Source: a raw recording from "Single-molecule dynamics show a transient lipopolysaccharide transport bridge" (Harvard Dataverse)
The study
The authors label one subunit of the machine at a time (LptA, B, C, D or E) in bacteria, inferred to be live Escherichia coli, and film single molecules by TIRF, which lights only the side of each cell next to the coverslip. These proteins carry LPS from the inner to the outer membrane.

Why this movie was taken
It is one of many tracking recordings, collected to compare LptA motion with and without arabinose induction of LptC(G153R), a mutant with disrupted binding to LptA. Here it is induced, according to the file name (dose unknown). Grey is labelled LptA, the periplasmic subunit; the file name suggests a JF dye. Cell outlines are not shown. 150 frames, 0.10 s apart, 0 to 15.2 s, from the start of a 51 s recording; no stimulus during it. The crop is 30.7 µm square, 0.080 µm per pixel, smoothed, static background subtracted, fixed contrast with the brightest objects saturated, no drift or bleach correction. Spots can vanish by bleaching, blinking or leaving the lit zone; some may be dye on the glass.

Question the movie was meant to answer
How do individual LptA spots move or stay in place when LptC(G153R) is induced, and how long do they remain visible?

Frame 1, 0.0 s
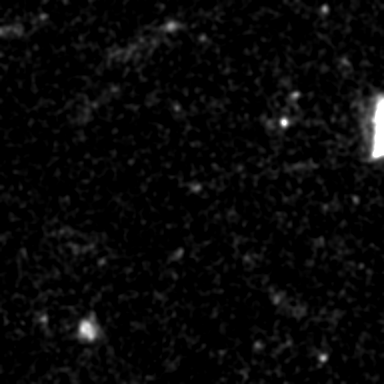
LptA is the periplasmic link in the machine that carries LPS to the cell surface. In work on E. coli, the inner-membrane transporter LptB2FG uses ATP to extract LPS and pass it to LptC. One or more LptA subunits then form a bridge across the periplasm to LptD/E, which inserts LPS into the outer membrane. An LptA held in a bridge should barely move, whereas unbound LptA should diffuse so fast that it blurs within a 0.1 s frame. LptC(G153R) binds LptA poorly, so induced mutant that displaces working LptC should leave fewer complete bridges. LptA could still be held by LptD, so a stationary spot would not by itself prove an intact bridge.

At the start, labelled LptA is sparse: a few compact spots, the sharpest with a dimmer neighbour less than 3 µm away, are candidates for single, slow molecules. Faint elongated patches several micrometres long, one with a brighter spot at its end, probably mark cells holding mobile or out-of-focus LptA, or autofluorescence. The saturated body cut off by the crop far exceeds any single molecule and may be a heavily stained, perhaps damaged cell, or a dye aggregate. Without outlines, some spots could be dye on glass, and one frame cannot separate bound from mobile LptA.

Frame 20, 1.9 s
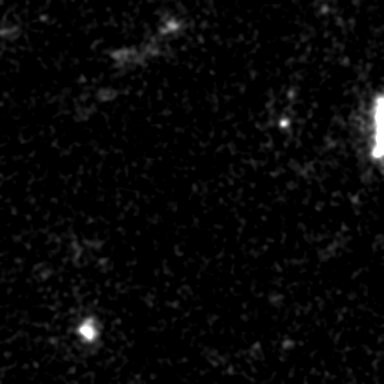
Labelled LptA now separates into molecules that stay put and molecules that do not. The sharpest spot holds its position within the blur of its own image for the full 1.9 s. Freely diffusing periplasmic LptA could not do this, so it is either anchored, perhaps through LptD or a surviving bridge, or is dye stuck to glass. Its dimmer neighbour drops out at about 0.3 s, returns and shifts by several hundred nanometres. That could be LptA held loosely or on a slowly drifting inner-membrane partner, or successive molecules in one cell.

Other LptA signals are brief: the compact spot near the lower edge is gone by 0.3 s, and another appears only around 1.0 s beside the elongated patch. Bleaching, blinking, unbinding or diffusion out of the lit zone could each explain this. Within that patch, the glow shifts from moment to moment while its end spot persists, as expected if mobile LptA is blurring inside a cell. The large lower body also persists, flickering in shape, so it probably holds many dyes.

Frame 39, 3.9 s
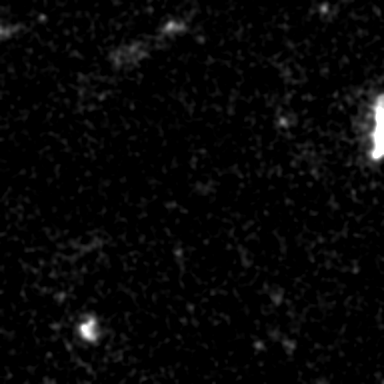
The brightest compact LptA site steps down to a lower level without leaving its place, then stays lit. It is bright to 2.4 s, loses about 60% of its signal between 2.5 and 2.6 s, and holds what is left to 3.9 s within about 0.2 µm of where it began. Its later flicker is no larger than that of steady spots, so it is not switching on and off. A single dye bleaching for good would drop to background, whereas a sharp step to a lasting remainder suggests at least two emitters at the site, one of which bleached or went dark. One dye changing its emission, or one of two LptA molecules leaving, cannot be excluded, so the step is no proof of LptA release. The wandering neighbour is last faintly detectable at about 2.4 s.

Elsewhere, a dim spot near the lower edge stays at the position it has had since the start, and a brighter one near the upper edge has been lit at one place in every frame. Immobile signals therefore persist despite induction, though dye on glass would look the same. The elongated patch still flickers diffusely, consistent with mobile LptA, while its end spot remains. The large lower body keeps changing its bright lobes but stays put, supporting many dyes.

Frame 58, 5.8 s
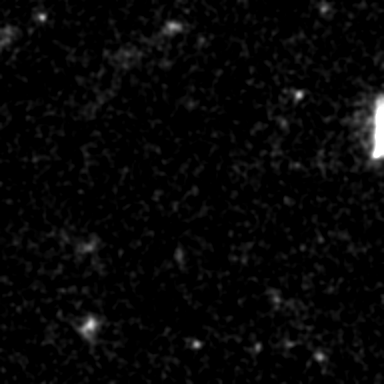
Fixed LptA sites keep their brightness while other molecules light up beside them. The remainder of the sharp spot stays at its lower level throughout, apart from frame-to-frame noise, always at the same site. About 2.5 µm away, a second compact spot becomes bright at 5.5 s and moves little to 5.8 s. Both are visible at 5.5 s, so the first did not simply jump there. The new spot lies within about 0.8 µm of where the first site's wandering neighbour was last seen, so it may belong to the same cell, as the same dye recovering or as a second molecule.

Near the lower edge, two compact spots appear at 5.6-5.7 s, too brief to judge for motion, while two dimmer ones stay in place, one of them lit in almost every frame since the start. The upper-edge spot also remains steady. Some LptA may therefore be held for seconds despite mutant induction, but fluorescent dye on glass could do the same. In the lobed lower body, the brightest part shifts by about 0.5 µm before the body dims at 5.8 s, consistent with several blinking dyes or confined LptA.

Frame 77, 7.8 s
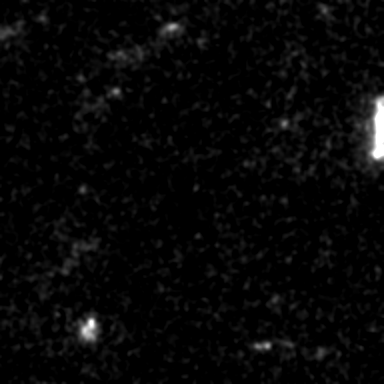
Labelled LptA now shows two behaviours side by side. The compact spot that appeared at 5.5 s travels: it creeps about 0.5 µm by 6.4 s, blurs and nearly disappears at 6.5 s, makes its largest shift at 6.6-6.7 s, and has moved about 1 µm by 7.1 s before vanishing at 7.2 s. About 2 µm away, the long-lived site stays lit at its lower level within roughly 0.1 µm, so stage drift cannot explain the movement.

The spread corresponds to roughly 0.1 µm²/s, far too slow for free LptA, so if this is one molecule it is probably tethered to a mobile inner-membrane partner, possibly LptC in LptB2FG, without a link to the outer membrane. Replacement by a second molecule at the large shift remains possible. The fixed site fits LptD anchoring, a bridge or dye on glass.

Near the lower edge two more spots move. One wanders within about 0.6 µm from 5.6 to 6.9 s and is then gone. Another, with dark gaps, covers about 0.9 µm between 5.7 and 6.5 s before it is lost. Slow LptA is therefore not confined to one place. Bleaching, blinking and release would all end these tracks in the same way.

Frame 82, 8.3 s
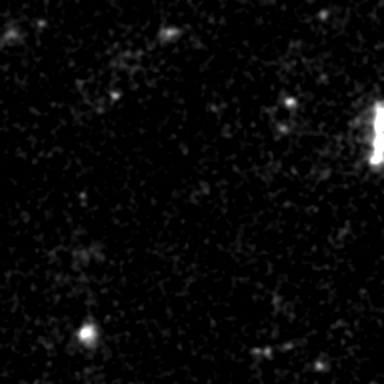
Slowly moving LptA reappears where it was seen before. The whole field, still until about 7.8 s, slips about 0.3-0.5 µm in one direction, so the stage or sample is drifting and only motion beyond that counts. Near the lower edge, a spot that sharpens at 7.9 s goes about 0.8 µm in the same direction by 8.3 s, while the pair beside it goes about 0.3 µm. It travels along the same stretch as the spot that was lost at 6.5 s, so one molecule that blinked, or several confined to one small cell area, could account for both. The extra half micrometre fits LptA carried by a diffusing inner-membrane partner, and would again be too slow for free LptA.

About 2 µm from the dim fixed site, another spot builds from faint at 8.1 s to bright at 8.2-8.3 s with little net movement. Once drift is allowed for, it lies within about 0.1-0.3 µm of where the travelling LptA vanished at 7.1 s. Recovery of that molecule from a dark state is the simplest reading, though return into the lit zone or capture of another mobile LptA would look alike. The lobed lower body brightens and rounds up, in keeping with many blinking dyes.

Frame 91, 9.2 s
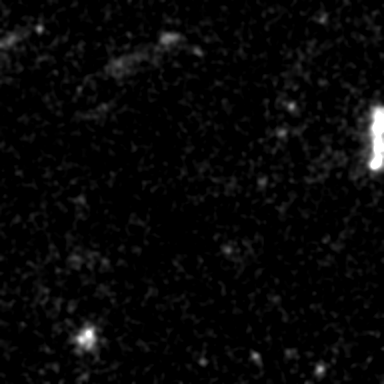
Labelled LptA mostly holds its relative positions here, while its brightness keeps changing. The LptA spot that brightened at 8.2-8.3 s nearly disappears at 8.6 s, returns at 8.8 s, fades at 8.9-9.0 s and partly recovers by 9.2 s. It stays about 2.2 µm from its neighbour while both drift roughly 0.4 µm with the field. This favours blinking or depth changes of a slowly moving or held LptA over a single capture event; rebinding is possible but not shown.

Near the lower edge, the spot that had outrun the drift now moves only with the field, to within about 0.3 µm. Its resting place is also where spots stood at 0.0 and 5.7 s, so it may simply have reached the end of the region open to it, or a favoured site. A switch from a mobile partner to an anchored one is possible but not needed. Of the pair beside it, the member that lit up at about 7.5 s is lost by 8.8 s, leaving the dim site that has been there since the start; bleaching, blinking or departure of the newcomer explains this better than a merger.

The elongated patch brightens diffusely over about 3 µm, consistent with mobile LptA blurring inside a cell, while its end spot remains.

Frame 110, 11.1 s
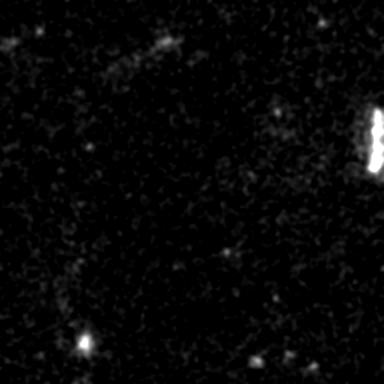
Held and slowly moving LptA signals still coexist. Near the upper edge, the spot that has been lit in every frame so far stays at one brightness and moves only with the slow field drift of about 0.3 µm. This fits LptA anchored at LptD or in a surviving bridge, though dye on glass would look the same. A mid-field LptA spot first seen at about 9.0 s also keeps one site through the interval, flickering.

Other LptA keeps moving. The upper member of the pair 2.2 µm apart shifts about 0.6 µm by 10.1 s, is dark or blurred until 10.5 s, and a spot then stands another 0.7 µm or so along at 10.6-11.1 s. This continues slow, confined diffusion if it is one molecule, but replacement during the gap is possible. The lower member fades. Near the lower edge, the spot that had come to rest is lost after 9.7 s; one that appears at 10.7-11.1 s lies about 0.7 µm back along its earlier path, which argues against lasting capture there if it is the same molecule.

A few micrometres above the lobed body, a spot lasts only from 9.4 to 10.0 s and shifts about 0.3 µm, too short a track to interpret. The patch's glow forms a streak about 7 µm long at 10.8 s, consistent with blurred mobile LptA in one long cell or two end to end.

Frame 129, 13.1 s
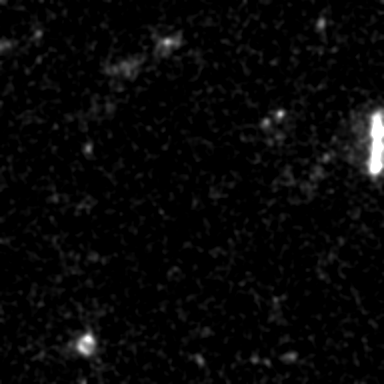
Most compact LptA signals now stay at their sites, and none makes a clear journey beyond the field's slow drift of about 0.2 µm. The upper-edge spot, lit in every frame so far, keeps its brightness and place. This is compatible with LptA held by LptD or a surviving bridge, though fixed dye on the glass would look the same. A mid-field LptA spot goes dark at about 11.8 s, returns at the same site at 12.2-12.4 s, is dark again by 12.5 s and shows briefly at 13.0 s, so blinking is more likely than release followed by rebinding.

Nearer the saturated body, an LptA site flickers and jitters over about 0.4 µm throughout. That is more than a fixed spot shows, so this LptA is probably restrained by a partner rather than stuck to glass. At 13.1 s a second spot appears 1.4 µm from it while the first remains, so this is probably another molecule lighting up or arriving, not a jump.

Along the lower edge, the long-lived dim site is bright at 11.1-11.6 s and then returns to its usual level, while another dim spot lights up about 1 µm away by 12.6 s. A second LptA that overlapped the site and then moved off, or an unrelated one, would both fit. The patch's glow keeps changing beside its fixed end spot, still consistent with mobile LptA.

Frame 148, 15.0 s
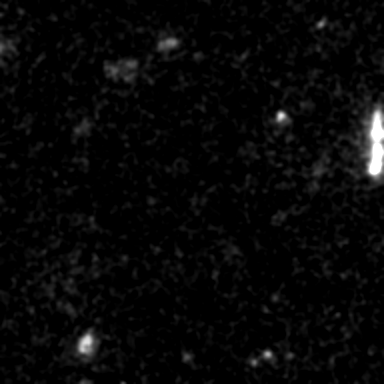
Held LptA and slowly moving LptA are both still present. Near the saturated body, the LptA site that had flickered for seconds and the newer one 1.4 µm away both stay visible to 14.2 s and dim around 14.3-14.4 s. They return at 14.5 s, the newer one now about 0.6 µm closer to the older. From 14.6 s a single spot, brighter than either had been, stands within about 0.3 µm of the older site. Recovery of the LptA already there fits, and the newer molecule may have moved in and merged with it below the resolution limit; bleaching of the newer one is equally possible.

Along the lower edge, an LptA spot seen again at 14.2 s shifts about 0.7 µm by 15.0 s while its neighbours move much less. If it is one molecule, it is probably riding a diffusing inner-membrane partner, and it lies where another LptA wandered at 5.6-6.9 s.

The upper-edge LptA spot has now held its place and its brightness for all 15 s, as anchored LptA with a durable dye, a small cluster or dye on glass would. Long-lived, immobile signals thus persist despite induction, but only comparison with uninduced cells could show whether LptC(G153R) makes them rarer.

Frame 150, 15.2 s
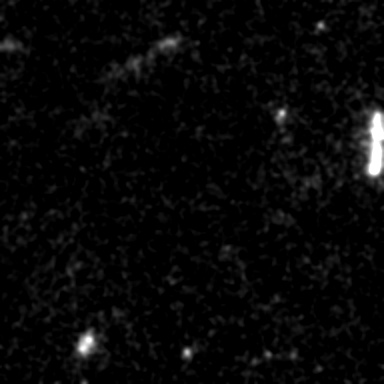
Over these last 0.2 s, held LptA stays put while the glow in the elongated patch keeps flickering. At 15.0 s the glow is a block separated from its end spot by about 2 µm; by 15.1 s a faint streak bridges that gap, and it persists at 15.2 s, about 7 µm long overall. This stretch has brightened and dimmed by similar amounts all along, so the bridge is not a separate event and cannot by itself show LptA crossing. Over the whole recording, however, the patch fluctuates over about half a micrometre and in step between successive frames, while the fixed upper-edge spot does not. That is what a few unbound or loosely held LptA molecules blurring through a long cell or two touching cells would produce, and steady autofluorescence alone would not.

The compact LptA spots near the upper edge and the saturated body shift by no more than about 0.2 µm, and the latter dims. Along the lower edge, one LptA spot brightens almost in place, while another fades without moving. Blinking or depth changes explain both more simply than binding and release, so disappearance alone cannot measure how long LptA stays bound.

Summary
In E. coli, LptB2FG extracts LPS from the inner membrane and LptC passes it to LptA, which bridges the periplasm to LptD. Here labelled LptA shows three behaviours. Some appears held: an upper-edge site is lit in every frame at constant brightness once about 1.3 µm of field drift, nearly all after 7.8 s, is allowed for, and a dim lower-edge site is lit in about nine frames in ten. The sharpest site is bright to 2.4 s, loses about 60% of its signal in one step at 2.5-2.6 s, and keeps the remainder at the same place until about 9 s, which suggests at least two emitters. Some moves slowly, at roughly 0.1 µm²/s, probably on an inner-membrane partner: one signal travels about 1 µm between 5.5 and 7.1 s, and others move along the lower edge at 5.6-6.9, 5.7-6.5, 7.9-8.3 and 14.2-15.2 s. A third population probably diffuses freely or nearly so, blurring into the changing glow of the elongated patch. The two largest bodies probably hold many dyes.

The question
The movie answers this partly. With LptC(G153R) induced, compact LptA spots either keep their sites or move slowly. Moving spots can be followed for about 1-2 s before they go dark, many other appearances last under 1 s, and fixed sites last from about 3 s to the full 15.2 s. Several signals return where they vanished (8.2, 8.8 and 12.2 s), so visible time is not binding time. Dye on glass cannot be excluded for the steadiest sites: in a recording from the same series with cell outlines, some steady spots lie clear of any cell. The jittering and travelling spots are harder to explain that way. One uninduced field from the dataset also holds sites lit throughout, so such sites are not specific to induction; whether the mutant makes them rarer cannot be judged from single fields.

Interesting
1. Moving LptA seems confined and revisits the same places. Near the saturated body, successive signals stay within a strip about 2.7 µm long for the whole movie, and near the lower edge a spot shuttles along about 1 µm, resting at one end at 8.3-9.7 s and reappearing part-way back at 10.7 s. The strip would suit one cell's envelope. A rest could be capture at LptD, but the return argues against lasting capture. Confidence is moderate, because dark gaps hide replacement. Two-colour tracking with LptD or LptC would test it.

2. Some sites never go dark. The upper-edge site shows no bleaching step in 15 s although it is dimmer than the brightest single spots. It may be a stable Lpt complex with a durable dye, a cluster, or dye on glass. Its persistence is certain, its cause is not. Fixed cells, untagged dye controls and cell outlines would help.

3. Averaged over time, the elongated patch has a constant outline about 6.7 µm long, narrower and dimmer in the middle, with a persistent broad signal at one end, while other dim rods nearby are about 3-4 µm. Two touching cells are therefore more likely than one filament. LptD depletion can produce filamentous E. coli (PMC10495129), but a link here is a guess. Membrane staining with and without arabinose would test it.

